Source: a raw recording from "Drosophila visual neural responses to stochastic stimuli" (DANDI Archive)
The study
The authors alter ion channel expression in single cell types of the fly motion-detection circuit and ask how input timing relates to the speed tuning of the direction-selective T4 (light-edge) and T5 (dark-edge) neurons.

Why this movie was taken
It is one of many recordings, collected to compare manipulated flies with controls, and was not chosen for what it shows. By its label, this female is a genetic control: Mi1 driver, no manipulation. T4 and T5 in the optic lobe of the living fly express GCaMP6f (brighter when calcium rises), imaged by two-photon at 930 nm. Left: fluorescence, fixed contrast. Right: dF/F against each pixel's 25th percentile in this clip, dim pixels damped, black -46.5% to white +631.1%. The clip is the first 780 of 12762 raw frames, 4 averaged per frame (about 0.31 s), 0 to 59.69 s at the stated 13 Hz (the series header says 3 Hz, taken as an error). Visual stimuli, including random gratings, were used in the session; what was shown in this clip, and when, is not stored. Horizontal stripes or uniform flicker are probably stray stimulus light. Frames appear already motion-corrected, which can leave black margins and jumps; remaining movement can also alter dF/F. Scale and orientation unknown; no structures labelled.

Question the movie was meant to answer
Does T4/T5 calcium fluorescence change during the session in this control fly, and if so where and when?

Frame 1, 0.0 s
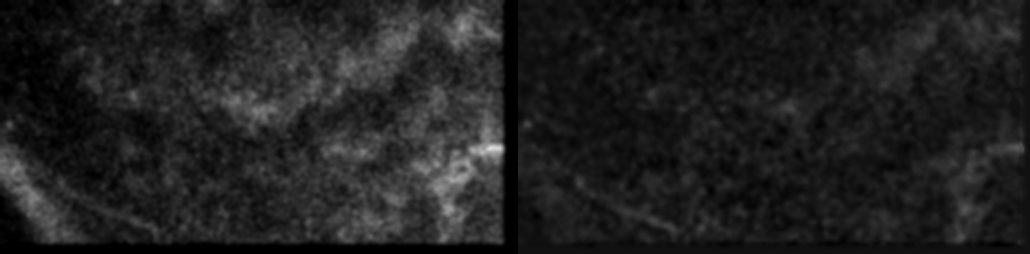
T4 and T5 are the fly's first strongly direction-selective neurons. From other work, T4 dendrites in medulla layer 10 compare light-edge signals from neighbouring columns, while T5 dendrites in the first lobula layer do the same for dark edges. Both send axons to the lobula plate, where four layers each represent one direction of motion (PMC7069908). Mi1 is a fast excitatory input to T4, so altering its channels could shift input timing and with it T4's speed tuning. This fly carries the Mi1 driver without the manipulation, so its circuit should show the normal responses. GCaMP6f reports calcium entering T4/T5 processes when they depolarise, smoothed by the indicator's slow decay.

At the start T4/T5 calcium is probably a little above rest: GCaMP6f gives a dim, patchy glow along a broad band of neuropil, with dF/F about 0.3–0.6 in much of the band and lower next to the dark gap. No group stands out strongly, so the patchiness probably reflects mainly how densely labelled processes are packed. A thin fibre-like line and the bright branching structure at one edge are raised too, but a small tissue displacement could produce that. Single cells and lobula plate layers cannot be assigned from this frame.

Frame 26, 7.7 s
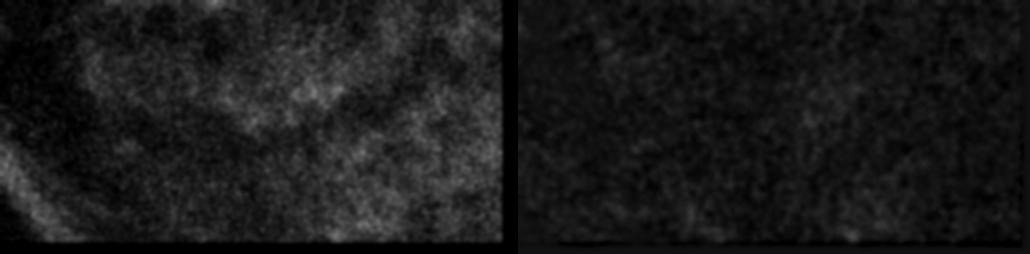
T4/T5 calcium rises briefly and broadly within the first second, then settles toward rest with no sustained response. GCaMP6f brightens over much of the neuropil on both sides of the gap at 0.3–0.6 s and declines gradually over the next few seconds. The tissue-free background stays constant, so added stray light is unlikely; an onset response to stimulus or scanning light is a guess. The bright branching processes and the thin fibre both lose contrast by 1.2 s, and weaker, blurred signal returns at the branch site around 2.5–3.7 s. Two separate structures fading together, the fibre along its whole length while the tissue shifts slightly, is better explained by the processes drifting out of the focal plane, which supports the earlier caution about displacement.

A small patch in the neuropil beyond the dark gap brightens at 2.5 s and is largely gone by 3.4 s. It could be a brief calcium transient in a few T4/T5 processes, but a single weak appearance cannot separate that from movement. A moving stimulus in their receptive fields would be expected to drive stronger, repeated local rises, so after the first seconds these cells are probably not being strongly driven.

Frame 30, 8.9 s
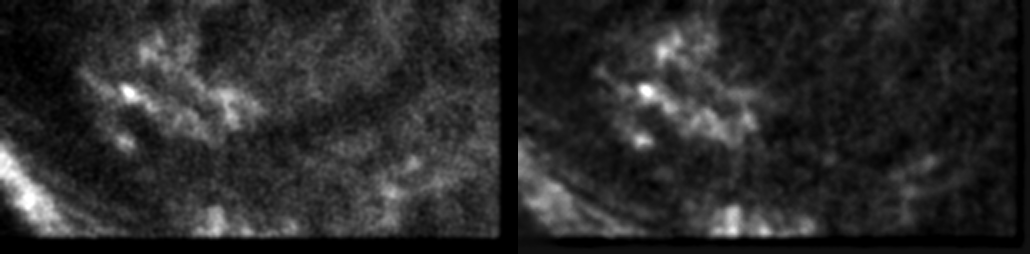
A subset of T4/T5 processes now shows the first strong GCaMP6f rise of the clip, most likely calcium entering as they depolarise. The rise begins faintly around 8.0 s in small patches near the lower tissue edge. By 8.3 s it reaches puncta and branches in the neuropil, and it then climbs steeply to 8.9 s. The dense band at the tissue corner brightens along with them, and a weaker patch appears across the dark gap. Most of the remaining neuropil stays near baseline, so this is not a uniform flash of stray light.

Several puncta and branches brighten in place over successive frames, which favours calcium over tissue drift, though a focal shift adding to the signal cannot be excluded. T4/T5 are retinotopic and tuned to direction, so a moving edge could drive some processes and leave their neighbours quiet. Stimulus timing is unknown, so that cause is a guess. The weak drive inferred earlier no longer holds for these processes.

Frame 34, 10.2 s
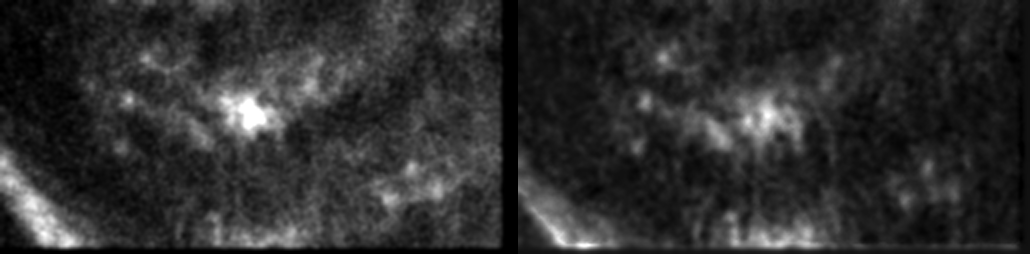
The calcium response is moving through the T4/T5 neuropil: the processes that responded first are recovering while their neighbours further along the band are still rising. The outlying puncta and upper branches stay strong to about 9.5 s, then fall to roughly half their peak by 10.2 s. Meanwhile the central cluster, which began climbing just before 8.9 s, becomes dense. Its near punctum peaks at 9.2–9.5 s and the processes on its far side are strongest by 10.2 s, with a faint rise extending further along the band.

The corner band shows the same order: its GCaMP6f signal about triples without the band widening, and the peak passes along it toward the lower tissue edge between 8.9 and 9.8 s. Displacement or defocus would not produce that, so calcium is probably rising there as well, perhaps in another retinotopic T4/T5 layer. Because neighbouring T4/T5 cells view neighbouring points in space, this order would fit a stimulus edge sweeping across their receptive fields, a guess without stimulus timing. The tissue shifts sideways by less than a tenth of the distance the activity travels, so drift is a poor explanation. The patch across the gap remains modestly active.

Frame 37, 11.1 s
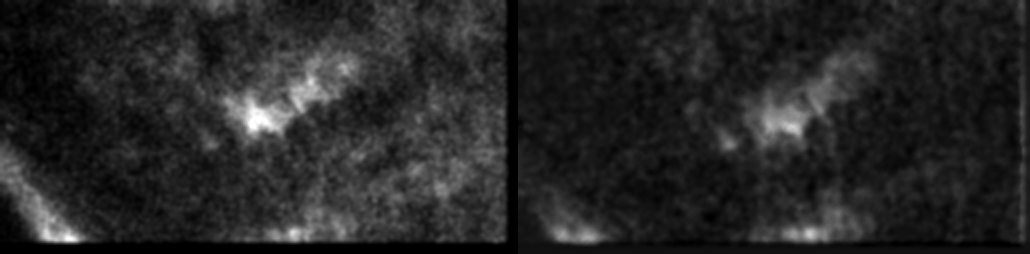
The calcium response keeps travelling along the T4/T5 band: the earliest processes are back near baseline, and neighbours further along now carry the signal. The outlying puncta and upper branches lose most of their GCaMP6f signal by 10.5 s. Within the central cluster the near side falls steadily, while the far side stays close to its peak, so the strongest part has passed over by 11.1 s. The adjoining stretch of band brightens by 10.5 s and holds its rise. One small process behind the cluster recovers more slowly than its neighbours.

Activity at the lower tissue edge shifts the same way, its near end fading to rest while its far end stays bright. The corner band follows suit: the end that peaked first has lost most of its signal by 11.1 s, while the end at the lower tissue edge remains strongly raised. The tissue moves slightly, but by much less than this, so three regions changing in parallel strengthens the case for a stimulus sweeping over retinotopically ordered cells, still a guess. The patch across the gap fades by 10.5 s.

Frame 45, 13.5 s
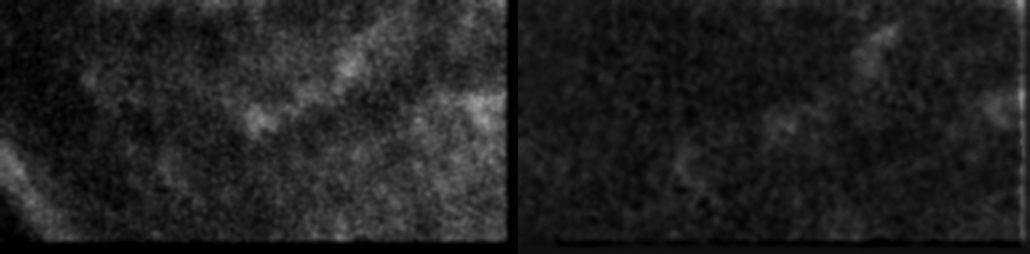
The T4/T5 response starts again in the outlying processes and runs along the band a second time, after which calcium falls in the centre. At 11.4 s the outlying groups are near rest while the central band is still raised from the first pass. By 12.0 s the upper branches, outlying puncta and corner band brighten again, a group of deeper puncta reaches its first strong peak at 12.3 s, and the adjoining stretch of band is strongest then too. By 12.9–13.5 s the central cluster has lost most of its signal and the remaining activity lies mainly farther along the band. A second stimulus pass would fit this, a guess.

Movement is mixed in. The thin fibre sharpens along its whole length from 11.7 to 12.0 s, a rounded cluster below the band flashes with it, and the tissue shifts slightly at the same moment. These are safer read as a brief change of focal plane, which may also exaggerate the 12.0 s rises. It does not explain the orderly shift along the band that follows. By 13.5 s only weak patches remain, one newly raised across the gap.

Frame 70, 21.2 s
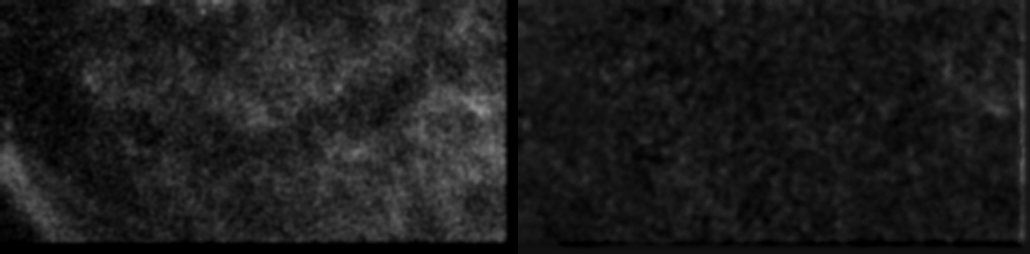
T4/T5 processes across the dark gap now give their strongest calcium response so far on that side, while the central band returns to baseline. The weak patch seen there at 13.5 s was its onset. GCaMP6f rises steeply in the outer puncta by 13.8 s, and about half a second later, at 14.5 s, the curved process nearer the gap joins, with weaker rises in nearby strands and at the tissue margin. The same curve stays recognisable as it dims at 16.0 and 17.2 s, its gap-side end lasting longest, and is near baseline by 18.8 s. The corner band hardly changes meanwhile, so calcium explains this better than a general focus change, although local tissue movement may add to it.

The curved process takes about 1.1 s to lose half its signal and keeps a tail for several seconds. GCaMP6-type sensors release calcium at roughly 1–5 per second at 20 °C (PMC5138832), a half-time of 0.7 s or less, so calcium entry or clearance was probably prolonged. Activity on opposite sides of the gap at different times could mean groups with different preferred directions or receptive fields, a guess. From 18.8 to 21.2 s the cells stay quiet, apart from a faint patch at the curve's far end.

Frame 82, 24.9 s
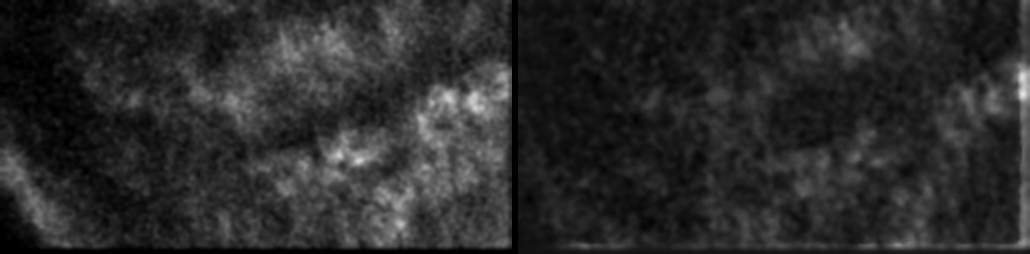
T4/T5 processes go from quiet to a broad but moderate calcium rise on both sides of the dark gap, the first time since the brief opening rise that the two sides build up together. The curved process and its puncta across the gap lead: GCaMP6f is already up there at 22.2 s, and by 23.4 s it has weakened. By 23.7 s a patch at the outer end of the band and another in its centre have risen, along with a group beside the gap. The outer patch gives way by 24.3 s to puncta nearer the centre, and by 24.9 s much of the neuropil flanking the gap is raised.

The gap stays dark and the corner band barely changes, which argues against stray light or a whole-field focus change. Tissue jitter, which also creates the bright dF/F margin, could still mimic some punctum changes. A wide-field stimulus recruiting many T4/T5 cells is a plausible guess, although the stepwise recruitment would also suit a moving one. This joint activity weakens my suggestion that the two sides hold differently tuned groups.

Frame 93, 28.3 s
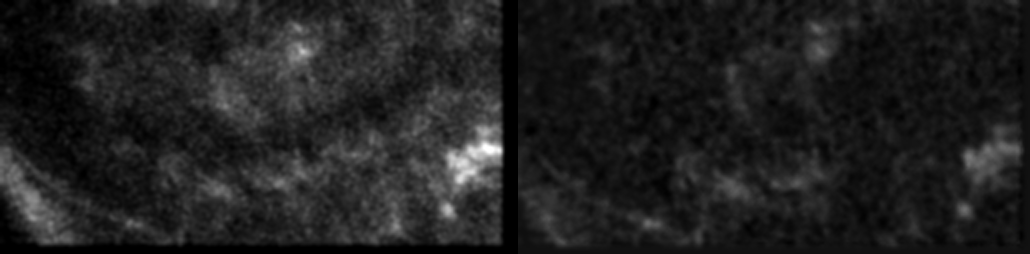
The broad rise in T4/T5 breaks up into compact local responses, which decay while a new one begins at the outer end of the neuropil. By 25.5 s GCaMP6f is concentrated in clusters on both sides of the dark gap. The outer group active at 24.9 s loses its contrast by 26.2 s, but the paired clusters stay raised to 26.5 s before weakening, the one nearest the lower tissue edge more clearly. Their persistence suggests sustained or repeated calcium entry.

A different outer group starts faintly by 27.1 s, gains a bright process by 27.7 s and is the strongest signal by 28.3 s. Its puncta and branches brighten roughly in place, so a new calcium response is likely. However, the field edge shifts and the thin fibre beside the corner band reappears, so a focal change probably adds to it and to the rearranged patches along the gap. This staggered timing would suit T4/T5 cells with different receptive fields or preferred directions, a guess, and fits a single wide-field response less well than I suggested earlier.

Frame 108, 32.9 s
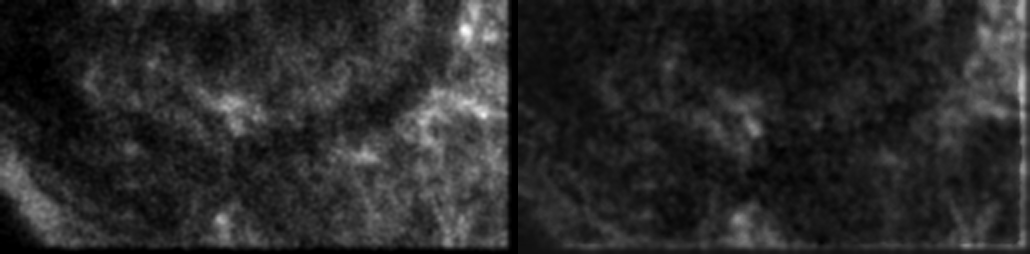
T4/T5 calcium falls almost to baseline across the neuropil, then rises again within about a second in a different set of processes. The outer group loses most of its GCaMP6f signal by 28.9 s, while puncta across the dark gap and clusters beside it stay raised. By 29.8 s mainly one cluster remains, and at 30.8 s nearly all processes are quiet. The outer group's rapid fade is compatible with a brief calcium transient, though the field edge also shifts. The fibre's return at 31.4 s, before neuropil activity recovers, again suggests a focal change.

A small cluster brightens at 32.0 s. Puncta beyond the gap begin to rise at 32.3 s and the central cluster at 32.6 s; by 32.9 s calcium is also raised along an arched process bordering the gap and, strongly, at the near end of the lower tissue edge. The arch follows a faint neuropil border visible earlier, and the corner band barely brightens, so local calcium entry is likely, with movement possibly contributing. Renewed visual drive of T4/T5 cells with different receptive fields is a guess.

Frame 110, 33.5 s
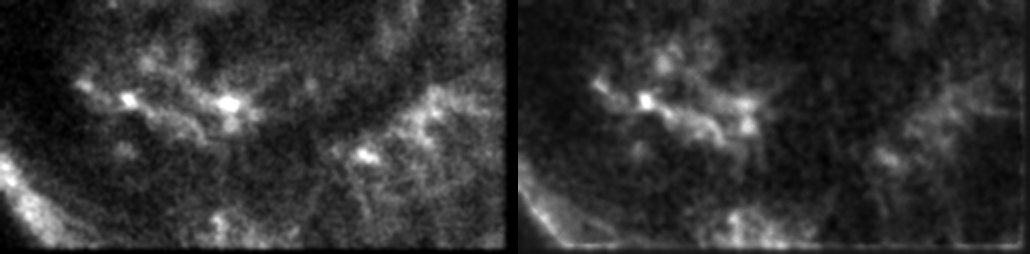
T4/T5 processes in the central neuropil now take over the calcium response, while those across the dark gap begin to decline. The central cluster already raised at 32.9 s is joined by 33.2 s by a continuous branching process and patches above it. By 33.5 s GCaMP6f climbs steeply in two compact puncta, and the branch's outer tip has lit up too. Across the gap, the arch and its neighbouring punctum have higher dF/F at 33.2 s and weaken by 33.5 s, so that side peaks slightly earlier. A staggered drive to cells with different receptive fields or preferred directions remains a guess.

The branch keeps its shape as it brightens and the gap stays dark, which favours calcium entry over stray light. The corner band brightens with the outlying processes, as it did from 8.3 s, and gains signal without widening, so it is probably responding too rather than shifting in focus. The combination of outlying puncta, branch, near lower edge and corner band closely repeats the one at 8.9 s, which supports renewed drive of the same T4/T5 groups. Thin fibres across the gap appear and disappear, so small movements still contribute there.

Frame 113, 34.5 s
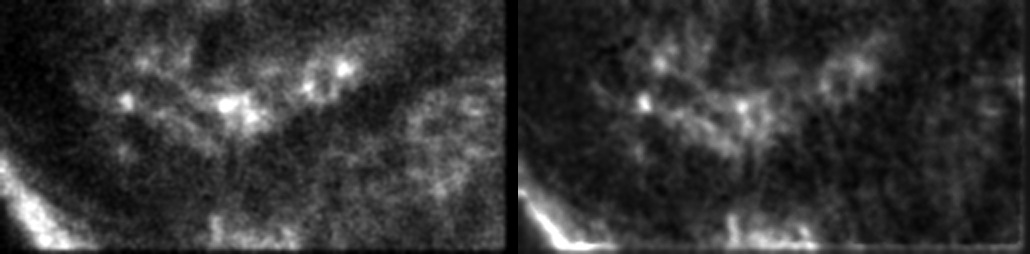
The T4/T5 response moves along the central neuropil again: processes across the dark gap and at the branch's outer tip recover, while a new group further along the band switches on. Across the gap, the bright punctum and arch lose most of their GCaMP6f signal by 33.8 s. The branch tip holds until 33.8 s, then fades. The central cluster stays strong and spreads toward the gap by 34.2 s, when the new group is only a diffuse glow. By 34.5 s that group contains two sharp puncta.

This order resembles the one at 8.9–11.1 s and supports the idea of a stimulus sweeping across retinotopically arranged receptive fields, still a guess. The corner band changes in parallel, one end peaking by 34.2 s while the end at the lower tissue edge keeps rising, so it too appears to carry a travelling calcium response. The loss across the gap within about 0.3 s is rapid but within reach of GCaMP6f decay; a different thin process appears there as it fades and the tissue shifts slightly, so movement may sharpen the new puncta.

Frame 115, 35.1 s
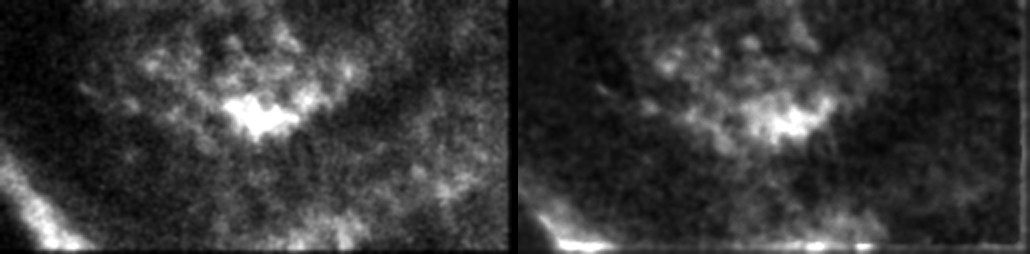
The central T4/T5 processes now carry the strongest calcium response of this episode, and neighbouring activity merges into it. Between 34.5 and 34.8 s the central cluster grows from a few puncta into a dense patch along the gap-facing border of the band. By 35.1 s it is brighter still, its highest dF/F having passed to the far side. Meanwhile the outlying punctum and the branch beside it decline, and new puncta appear deeper in the neuropil.

At the lower tissue edge activity moves the same way, farther than the tissue itself shifts, as at 11.1 s. In the corner band the end that peaked first falls while the end at the lower tissue edge stays bright and rises. Three regions repeating this order favours recruitment of retinotopic T4/T5 cells by a moving stimulus, still a guess. The order is not strictly one-way: the sharp puncta further along weaken by 34.8–35.1 s, before the cluster's far side peaks, although processes between them are still gaining at 34.8 s. A small displacement between 34.5 and 34.8 s helps to blur those puncta, but the group's rise is larger than that shift explains.

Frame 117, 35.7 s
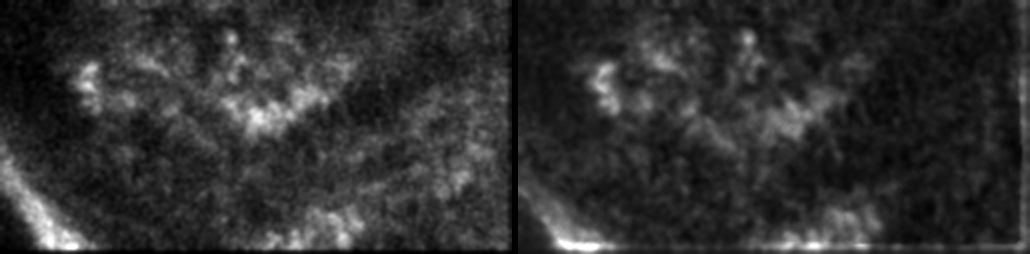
The T4/T5 response restarts in the outlying processes as the main response at the centre of the band winds down. At 35.4 s GCaMP6f climbs again in the outlying punctum, the upper branches and the branch beside them, and the corner band rises slightly with them. By 35.7 s these are fading and a compact, curved process at the outer end, a diffuse glow at 35.4 s, is bright. The central cluster narrows at 35.4 s and has lost about a third of its peak signal by 35.7 s. It stays in place with its outline recognisable, so falling calcium read through the indicator's decay explains this better than a general focus loss.

A deeper punctum holds its signal throughout, perhaps from continued calcium entry. The return to the outer end after the centre resembles 12.0 s, when the same outlying groups rose again after the first sweep; that event coincided with movement, but a second occurrence makes a second stimulus pass more likely, still a guess. The abrupt sharpening of the curved process, and a strand beside the cluster that stands out at 35.4 s and then dims, suggest focus contributes.

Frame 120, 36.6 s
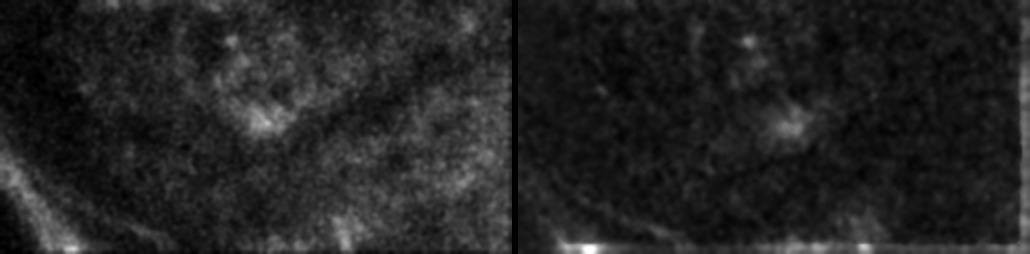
The T4/T5 response now subsides across the neuropil, and the outer group that had just appeared is lost before the older central activity. At the outer end, the curved process shrinks to one oblique strand by 36.0 s, is faint at 36.3 s and gone by 36.6 s; its inner neighbours fade mostly within the first 0.3 s. The central cluster instead narrows to its gap-facing core and weakens gradually, as does the activity at the lower tissue edge. The deeper punctum holds its place and dims only slowly, so calcium entry there probably lasts longer.

Falling calcium read through GCaMP6f decay fits the gradual fade at the centre. The corner band also empties in order, the end that responded first recovering before the end at the lower tissue edge, which fits the close of a travelling response. The outer group's abrupt loss and change of shape are faster than its neighbours', and the thin fibre beside the corner band stands out by 36.3 s, so a small focal change may exaggerate that loss. No new group takes over, so the drive to these cells may have eased, a guess.

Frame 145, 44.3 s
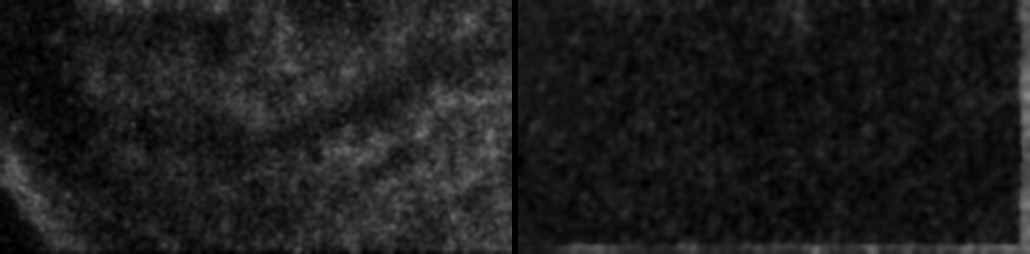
T4/T5 calcium finishes falling and the neuropil settles into its quietest stretch since this last episode began. The central cluster shrinks to a small gap-facing core by 37.8 s and is at baseline by 39.1 s. The deeper punctum and its neighbours outlast it, with a trace still present at 39.1 s but gone by 40.6 s. This supports longer calcium entry or slower clearance there. The resting GCaMP6f glow and the dark gap stay recognisable, so the quiet is probably a true return to resting calcium rather than loss of the focal plane.

Across the gap, processes at the field edge brighten at 39.1 s and, in a slightly different place, at 43.1 s; each signal is absent in the next frame shown, over a second later. Both extend a little inward, so brief local calcium responses are possible, but tissue shifting at that edge could produce them too. The sustained quiet strengthens the idea that visual drive eased, perhaps in a pause between stimuli, a guess.

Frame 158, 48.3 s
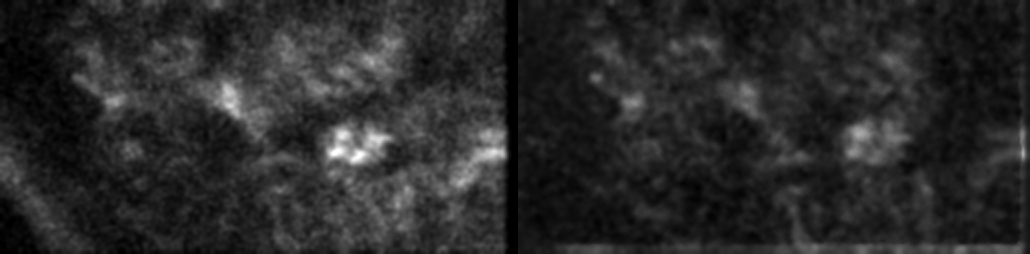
T4/T5 begin a new episode with a weak rise far along the band, followed by different groups responding within about a second on both sides of the dark gap. Calcium is raised modestly at the far stretch of the band from about 45.5 s and stays so for nearly three seconds; a weak patch at the near end of the lower tissue edge joins at 46.5 s. A few other strands and puncta that stand out at 45.5 s are mostly lost by 46.2 s, too fleeting to separate from movement. GCaMP6f then rises steeply from 47.4 to 47.7 s in a cluster on the gap-facing border, and in an outlying process by 48.0 s. By 48.3 s this cluster has narrowed to a core in almost the same place, while a compact group across the gap, quiet 0.6 s earlier, has become the brightest, and outlying puncta have joined in.

The gap stays dark and the corner band does not respond this time, so local calcium entry is likely. However, an oblique process beside the cluster vanishes within 0.6 s and the corner band looks softer, so a focal shift probably adds to the rearrangement. Renewed visual drive after a pause fits, but remains a guess.

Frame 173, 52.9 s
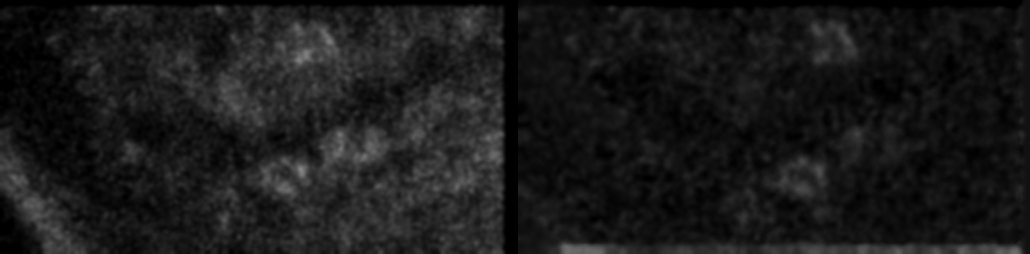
A compact group of T4/T5 processes across the dark gap sustains calcium for about three seconds, then falls back while the rest of the episode dies down. Its GCaMP6f dips slightly at 49.2 s, peaks at 49.8–50.5 s, stays strong to 51.4 s and is weak by 52.3 s. The same two bright puncta remain recognisable throughout, so repeated or prolonged calcium entry is more likely than drift, although focus could explain the dip. A neighbouring group rises later, mainly by 50.5 s, and outlasts it as a faint, changing outline at 52.9 s.

On the other side, the outlying puncta are lost by 49.2 s and the central cluster is down to a weak remnant that does not recover. Instead, the processes above it rise by 50.5–51.1 s, in one patch toward the upper branches and another deeper in the centre, the latter persisting to 52.9 s. This joint rise could reflect renewed drive shared by both sides, a guess; similar groups were active together at 25–27 s, which supports repeated drive. Thin fibres come and go from 49.2 to 50.5 s and the field edges shift, so movement probably contributes. The continued response in one group fits local receptive fields better than uniform drive.

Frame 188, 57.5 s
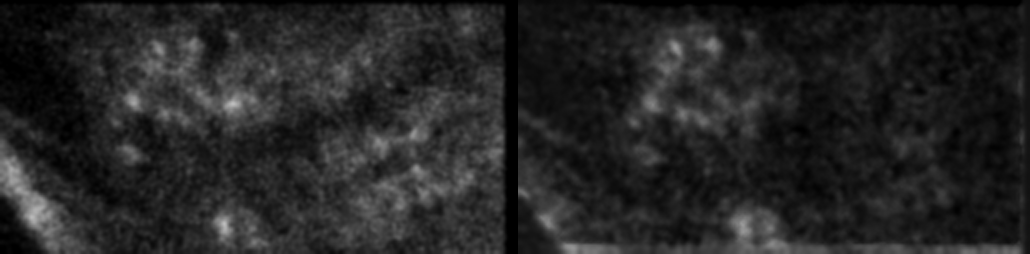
T4/T5 calcium settles to rest by about 56 s, and a new, strong local response has then appeared by 57.5 s. The groups still raised on both sides of the dark gap at 52.9 s lose contrast by 53.5 s, but the compact group across the gap brightens once more at 53.8 s and is gone by 54.5 s, a brief calcium transient at a familiar site. Weaker processes close by stand out at 54.5 s, displaced and differently shaped, so focus could explain those as well as calcium. At 56.0 and 56.6 s the resting GCaMP6f glow and gap remain recognisable, which supports a true quiet state.

The new response starts at 57.2 s. By 57.5 s, outlying puncta and branches and a compact cluster at the lower tissue edge are bright, while much of the neuropil farther along stays near baseline. The corner band rises with them, as it did at 8.3–8.9 and 33.2–33.5 s. This pattern resembles both earlier times, and the three onsets lie about 24–25 s apart, so the same retinotopic T4/T5 groups may have been driven again by a similar stimulus, a guess. The thin fibre nearby returns as well, so a small displacement may add to the rise.

